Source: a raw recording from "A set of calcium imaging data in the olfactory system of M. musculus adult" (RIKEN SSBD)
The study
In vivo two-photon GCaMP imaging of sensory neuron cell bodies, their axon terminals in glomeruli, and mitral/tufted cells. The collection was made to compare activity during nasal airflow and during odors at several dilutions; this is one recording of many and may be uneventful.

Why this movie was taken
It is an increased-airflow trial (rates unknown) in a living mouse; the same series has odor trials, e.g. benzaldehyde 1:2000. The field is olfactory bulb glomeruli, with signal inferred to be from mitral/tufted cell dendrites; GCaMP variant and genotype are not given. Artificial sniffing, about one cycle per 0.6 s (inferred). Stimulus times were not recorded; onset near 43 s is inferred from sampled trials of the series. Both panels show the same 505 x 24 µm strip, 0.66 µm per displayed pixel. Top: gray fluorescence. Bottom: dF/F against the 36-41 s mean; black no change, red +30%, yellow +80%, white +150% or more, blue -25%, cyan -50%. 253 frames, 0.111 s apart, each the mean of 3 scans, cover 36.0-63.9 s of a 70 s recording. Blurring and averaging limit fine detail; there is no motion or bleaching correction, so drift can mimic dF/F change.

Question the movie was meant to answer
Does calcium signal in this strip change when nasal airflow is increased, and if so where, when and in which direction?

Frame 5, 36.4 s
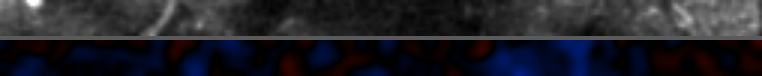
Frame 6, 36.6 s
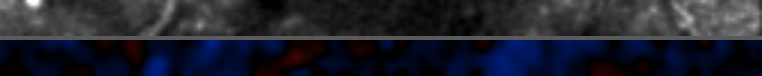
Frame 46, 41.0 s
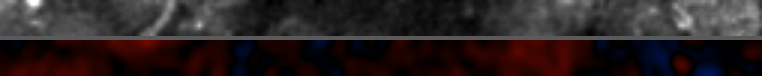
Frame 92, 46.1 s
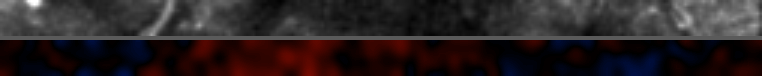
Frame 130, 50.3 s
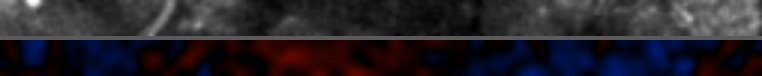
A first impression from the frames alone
Airflow step adds a tonic calcium offset while the sniff swing stays near its baseline size. Seen: at 43.8–43.9 s the whole cycle moves up by about 15% (troughs near +5%, peaks near +24%), while the swing stays at 19–20% against 17–18% before. The offset then fades and the rhythm persists. Inference: steady drive and pulsed drive are handled separately, as if a sustained component is added and then filtered out by receptor-neuron adaptation or intraglomerular inhibition. Stronger flow simply scaling every pulse would have enlarged the swing. Slow GCaMP decay or partial saturation could also hide a phasic increase.

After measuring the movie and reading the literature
Stronger airflow lifts calcium more than sniff swings
At the presumed airflow step, one of five responding areas in one mouse's smell bulb brightened by about a quarter to a third while its sniff-by-sniff swing grew only 8-14%; the other four increased their swing by half to double, and an odor trial gave that area nearly the same brightness step.

What cannot be tested comes first: there is one airflow trial, no flow trace, no second indicator and no drug. Two tests that could be run went against a broad reading. The benzaldehyde trial gives this glomerulus, G1, almost the same step at the same time (0.048 against 0.052), so the offset is not specific to the airflow trial. And only 1 of 5 responding regions shows it: A, B, C and D raise their sniff swing 1.5 to 2.1 times.

Within G1 the observation holds. The whole sniff cycle moves up: on the colour scale from about +7/-9% to about +22/+4% in the first cycles. On the linearised gray panel the mean rises 28-34% while the swing rises 8-14%, more than in any of 49 overlapping baseline windows. So swing is not constant; it lags the mean. In 10 of 10 sub-blocks of G1 the mean rises by the larger fraction, narrowly in two. The offset fades with a time constant of 2.9 s, and frequency and phase do not change.

Imaging faults do not explain the step. Nothing shifts laterally then, nothing clips, the offset has the footprint of the rhythm (r 0.97), and neighbouring tissue rises a quarter as much or less. Averaging three scans dampens swing equally before and after. The dip after 56 s is less safe because the field had drifted.

The mechanism is untested. A linear indicator, slow or fast, scales swing and pulsatile mean alike, and G1's numbers strain that; but the black level is unknown and one choice of background raises the swing gain to 1.23, so simple scaling is not excluded. G1 also starts with by far the largest swing, so a ceiling in firing or indicator could look like addition. It is not fully clipped, since it swings to 49% in the odor trial. Receptor adaptation and bulbar inhibition could both give the fading offset and cannot be told apart.

Unequal effects of flow on tonic and phasic glomerular signals are known from rat voltage-dye imaging with odor (PMC3398873), and the slow field rhythm in clean air was reported not to change with flow (PMC3027679). The likely source paper, Iwata et al. 2017, could not be opened; a later paper says it reports phase unchanged across airflow rates. What is left as new is small: the time course of one step, and the contrast between one region that mostly adds and four that increase their swing. Repeat trials with recorded flow would decide it.

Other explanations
1. Compressive indicator or firing nonlinearity, with plain or near-linear gain beneath it (30%). For: G1 has by far the largest resting swing; in the odor trial swing is 43.6% at the highest mean (+43%), and 46-49% as the mean falls to +17%; background choice allows a gain up to 1.23. Against: G1 can swing to 49%, so it is not clipped, yet at mean +10% in the airflow trial it has no extra swing (38.8-39.6%).
2. Onset effect common to both trials: valve, flow or contaminant (15%). For: steps at the same time and size in G1 (0.052/0.048) and B (0.057/0.054). Against: odor trial also moves G1 phase by about +0.3 rad, keeps swing raised, and suppresses G1 after offset; A steps only in the airflow trial (+14% v -1%).
3. Shared neuropil haze (7%). For: dim centre D rises. Against: nearest ring rises a quarter or less; left- and right-ring subtraction leave 0.033 and 0.041 of the rise.
4. Motion, focus, bleaching or blood flow (3%). Against: no lateral shift at the step, rise in about 0.2 s, L flat, E not raised. Axial motion untested.

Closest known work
Nearest opened: PMC3398873: rat voltage-dye imaging of odor-evoked glomerular signals under artificial sniffing; tonic component depends mainly on flow rate, phasic largely on inspiration volume and less on flow; maps overlap. Same: flow acts unequally on the two components. Differs: odor, voltage dye, rat, flow set between trials. Left as new: a within-trial step labelled airflow only, its 2.9 s decay, and unequal swing gain between neighbouring regions, all from one trial.
PMC3027679 (opened): rat, deodorized air; slow LFP amplitude unchanged when flow was lowered or raised; mitral rate lower at low flow, no difference basal to high. Same: rhythm amplitude insensitive to flow. Differs: electrophysiology, no tonic rise at high flow.
PMC13116878 (opened): basal glomerular activity depends on airflow, varying by glomerulus; no step or mean/swing split in passages read.
PMC7378796 (opened): sniff-locking in GCaMP; no flow step in passages read.
PMC12506969 (opened): airflow discrimination; describes Iwata 2017.
PMC6596515: not in the open collection, unread.

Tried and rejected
Rejected: full detector saturation (none in G1); haze as main cause; duplicate frames (none) and lateral motion at the step; sniff-frequency change (1.664 to 1.6645 Hz); changed pulse shape (harmonic ratio 0.19 to 0.18).
Withdrawn: that a slow linear indicator hiding a phasic gain is ruled out; it depends on black level and background.
Raw-data handling: averaging 3 scans and sampling about 5.4 frames per 0.6 s cycle lowers measured swing equally before and after, since frequency and pulse shape did not change, so it cannot make the offset; very fast peaks could be under-read. The 4 µm blur affects only the colour panel and is small against the 63 µm G1. Undefined black level changes percentages, not the swing ratio. The excerpt is one narrow strip and 28 of 70 s, so activity before 36 s and outside the strip is unseen.
First registration script failed, rerun. Registration of the right end in the odor movie failed and was ignored. Colour panel above +30% was not used.

